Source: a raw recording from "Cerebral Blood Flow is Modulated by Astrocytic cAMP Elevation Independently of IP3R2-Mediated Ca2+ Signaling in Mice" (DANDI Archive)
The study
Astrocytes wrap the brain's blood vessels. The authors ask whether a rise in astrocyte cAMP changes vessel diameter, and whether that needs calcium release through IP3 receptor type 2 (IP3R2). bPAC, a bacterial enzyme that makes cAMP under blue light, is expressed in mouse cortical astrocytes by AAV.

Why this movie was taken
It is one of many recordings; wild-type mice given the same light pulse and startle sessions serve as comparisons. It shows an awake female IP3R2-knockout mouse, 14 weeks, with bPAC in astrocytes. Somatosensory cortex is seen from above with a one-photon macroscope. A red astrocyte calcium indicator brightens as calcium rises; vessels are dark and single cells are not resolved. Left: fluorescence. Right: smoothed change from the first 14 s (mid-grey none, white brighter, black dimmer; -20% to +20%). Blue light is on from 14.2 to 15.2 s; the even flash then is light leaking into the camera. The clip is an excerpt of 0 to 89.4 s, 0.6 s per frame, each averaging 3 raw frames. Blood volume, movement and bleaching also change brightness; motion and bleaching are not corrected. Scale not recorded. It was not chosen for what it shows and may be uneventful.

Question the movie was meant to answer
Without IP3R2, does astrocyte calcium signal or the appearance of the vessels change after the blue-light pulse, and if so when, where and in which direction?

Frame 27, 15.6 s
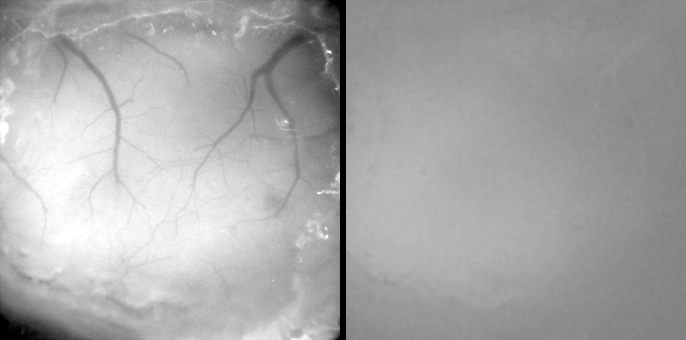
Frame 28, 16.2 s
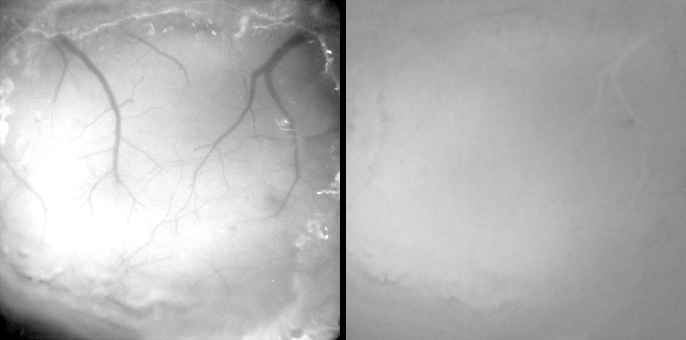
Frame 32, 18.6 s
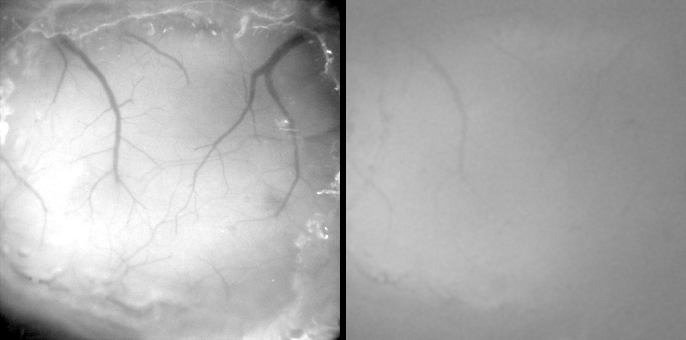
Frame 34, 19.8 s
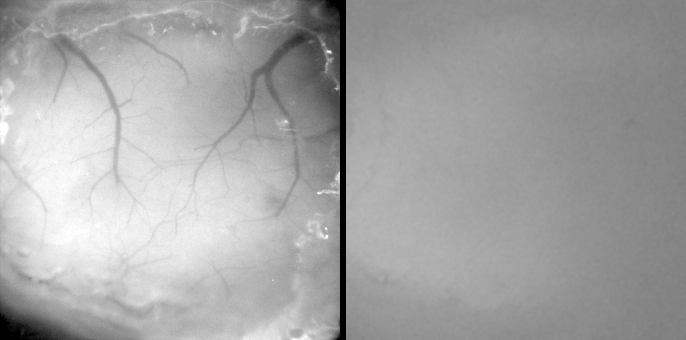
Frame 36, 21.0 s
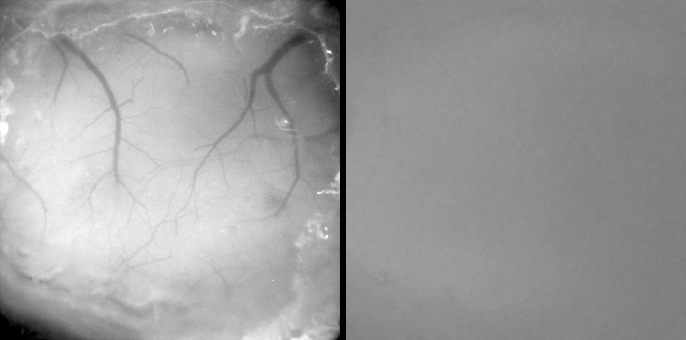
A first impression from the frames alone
Astrocyte indicator signal keeps growing after the light is off, in an animal without IP3R2. Seen: the tissue is 7-8% above baseline in the left and lower cortex at 15.6 s. It then rises to over 11% at 16.2 s and about 13% at 16.8 to 17.4 s, and is almost gone by 23.4 s. Resting swings are about 2%. Known: IP3R2 is the main astrocyte calcium-release channel, and in R-GECO1 a blue-light photoeffect decays from light-off with a half-life under a second. Growth in the dark therefore does not fit a simple photoeffect or leak. Inference: calcium enters or is released by another route, possibly helped by cAMP. Calcium entering from neurons' potassium or glutamate output, pH change, or a slowly reacting indicator photoproduct remain alternatives. The summary reports a smaller repeat without growth in this mouse, so the response is variable.

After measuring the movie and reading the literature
Brain-surface glow keeps rising after blue flash
After a one-second blue flash, red fluorescence from mouse cortex kept rising for one to two seconds in the dark in 4 of 5 recordings, from three mice lacking the calcium channel IP3R2 and one normal mouse, but no available control can show whether the rise is calcium or a light effect on the dye protein.

The deciding test is missing: no movie gives the same pulse without bPAC or with a calcium-blind red protein. The first reader's observation holds, but its calcium reading cannot be decided.

In this IP3R2-knockout mouse the lower left cortex is 8% above baseline just after the light, climbs to 13.5% by 16.8 s and is back by about 24 s. Movement is negligible, and the right panel is neither saturated nor smoothed in time. About two points of the rise are field-wide, shared with the margin. The local growth of 3.1 points still exceeds every no-pulse window in the movie (maximum 1.5).

Growth beats its own null in 4 of 5 recordings: one from each of 3 knockout mice and the single wild-type recording. Outside the main movie the excess is narrow. The same mouse's second recording does not grow (0.08 against 0.99). So the rise is not special to losing IP3R2, and it varies within a mouse.

Blood loss could brighten tissue, but vessel width is unchanged during the rise in a measure that detects a synthetic 5% widening; about 1% widening follows. Startle is a weak candidate because the signal is local, though startle times in the comparison session are unknown.

The serious rival is the indicator itself. R-GECO-type indicators brighten under blue light without calcium. Published R-GECO1 kinetics are a single decay of about 1 s, and a single decay misses the rise here even with an offset. But the calcium-bound form dims and recovers over about 1 s, so calcium that rose during the pulse might only be unmasked later. Near-uniform rise ratios within a movie and one fixed place in all mice also suit a photoproduct. Against fixed photochemistry, two recordings of one mouse with similar blue leak differ about threefold in size, and in shape. Blue light alone did not raise astrocyte calcium in naive mice.

I give about 45% to calcium and about 30% to cAMP as its trigger; these are judgements, not measurements. The nearest paper read shows a cAMP step leading to calcium in cultured astrocytes (PMC4169180), but through PLC. What would be new is that step in awake cortex without IP3R2, if it is calcium. The source paper could not be read, only its title, and may already plot these traces.

One lead only: the wild-type signal was still 2.2% above baseline at about 24-30 s while all four knockout recordings were below it, but that is one animal of different sex and age.

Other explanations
1. Slow or multistate indicator photochemistry (about 35%). For: jRGECO1a has calcium-independent photoswitching, as large as synchronous events; uniform ratio within a movie; fixed place. Against: published relative decays in one phase. Its calcium-bound form dims about 40% and recovers in about 1 s: recovery could create part of the growth or hide calcium that rose during the pulse, so growth in the dark does not date the calcium; recovery alone would not overshoot to 13%.
2. Field-wide change from arousal, blood volume or instrument (about 12% as main cause; contributes about 1.9 points). Against: local growth beats all no-pulse windows after margin subtraction in 4 of 5 recordings. For: narrow margins in three of those.
3. Blood loss brightening tissue (about 4%). Against: vessel width unchanged during the rise; vessels become darker relative to surroundings (to about -1.5%), which a brighter parenchyma also gives. Known blue-light effect is dilation.
4. Light still on (about 2%). Against: margin 12.3 to 2.6% by 15.6 s; but that 2.6% is not zero and raw 0.2 s frames were not available.
5. Motion or saturation (about 2%): not seen.
6. Startle/noradrenaline (counted within the 45% calcium, about 5%): the signal is local; startle times unknown, so weakly tested.

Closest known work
Nearest: PMC4169180 (passages opened). In cultured astrocytes a blue-light Gs-coupled receptor raises calcium through adenylate cyclase, PLC and released ATP, variably on repetition. Same: light, cAMP step, calcium. Differs: culture, receptor, PLC-dependent, no IP3R2 knockout. Left as new: a slow post-pulse rise in awake IP3R2-knockout cortex with bPAC, if it is calcium.
PMC3586699 (opened): R-GECO1 photoactivation, single-phase about 1 s; the same artefact risk without the late rise.
PMC4846379, PMC13167472 (opened): jRGECO1a and RCaMP3 photoswitching.
PMC12554215 (opened): red-light cyclase in astrocytes of IP3R2 knockouts still potentiates synapses; no light-evoked calcium trace in the passages read.
PMC10487464 (opened): 1 s blue light, astrocyte Gq receptor, calcium about 30 s; no cAMP tool.
PMC5290324 (opened): blue light dilates vessels without an astrocyte calcium rise.
PMC6981284 (opened): startle raises astrocyte calcium, not cAMP.

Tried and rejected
Went against my reading: 114 shows no growth beyond noise; rise ratios within a movie are near uniform, so the test for two separable processes failed; in 103, 106 and 076 growth beats the null only narrowly; part of the main rise is field-wide.
Dropped: straight-line vessel widths (contrast 0.1-1.9%, too noisy), replaced by row-aligned profiles with a synthetic control. Left-panel traces where saturated. Leak map against response map, r 0.21-0.76, does not separate beam from expression. Masks drawn at the peak could favour growth, so masks from 15.6 s and a fixed box were used in a check.
Not possible: raw 0.2 s frames; recording order within the mouse (adaptation); bPAC-free control.
Projection and averaging: each frame averages three raw frames. Frame 27 (15.6-16.0 s) is wholly after light-off, and averaging a decaying signal cannot make it rise; averaging does blur the onset. Widefield light mixes depths and spreads signal, so cells, endfeet and out-of-focus tissue cannot be separated. The clip's start and end cannot produce the rise.

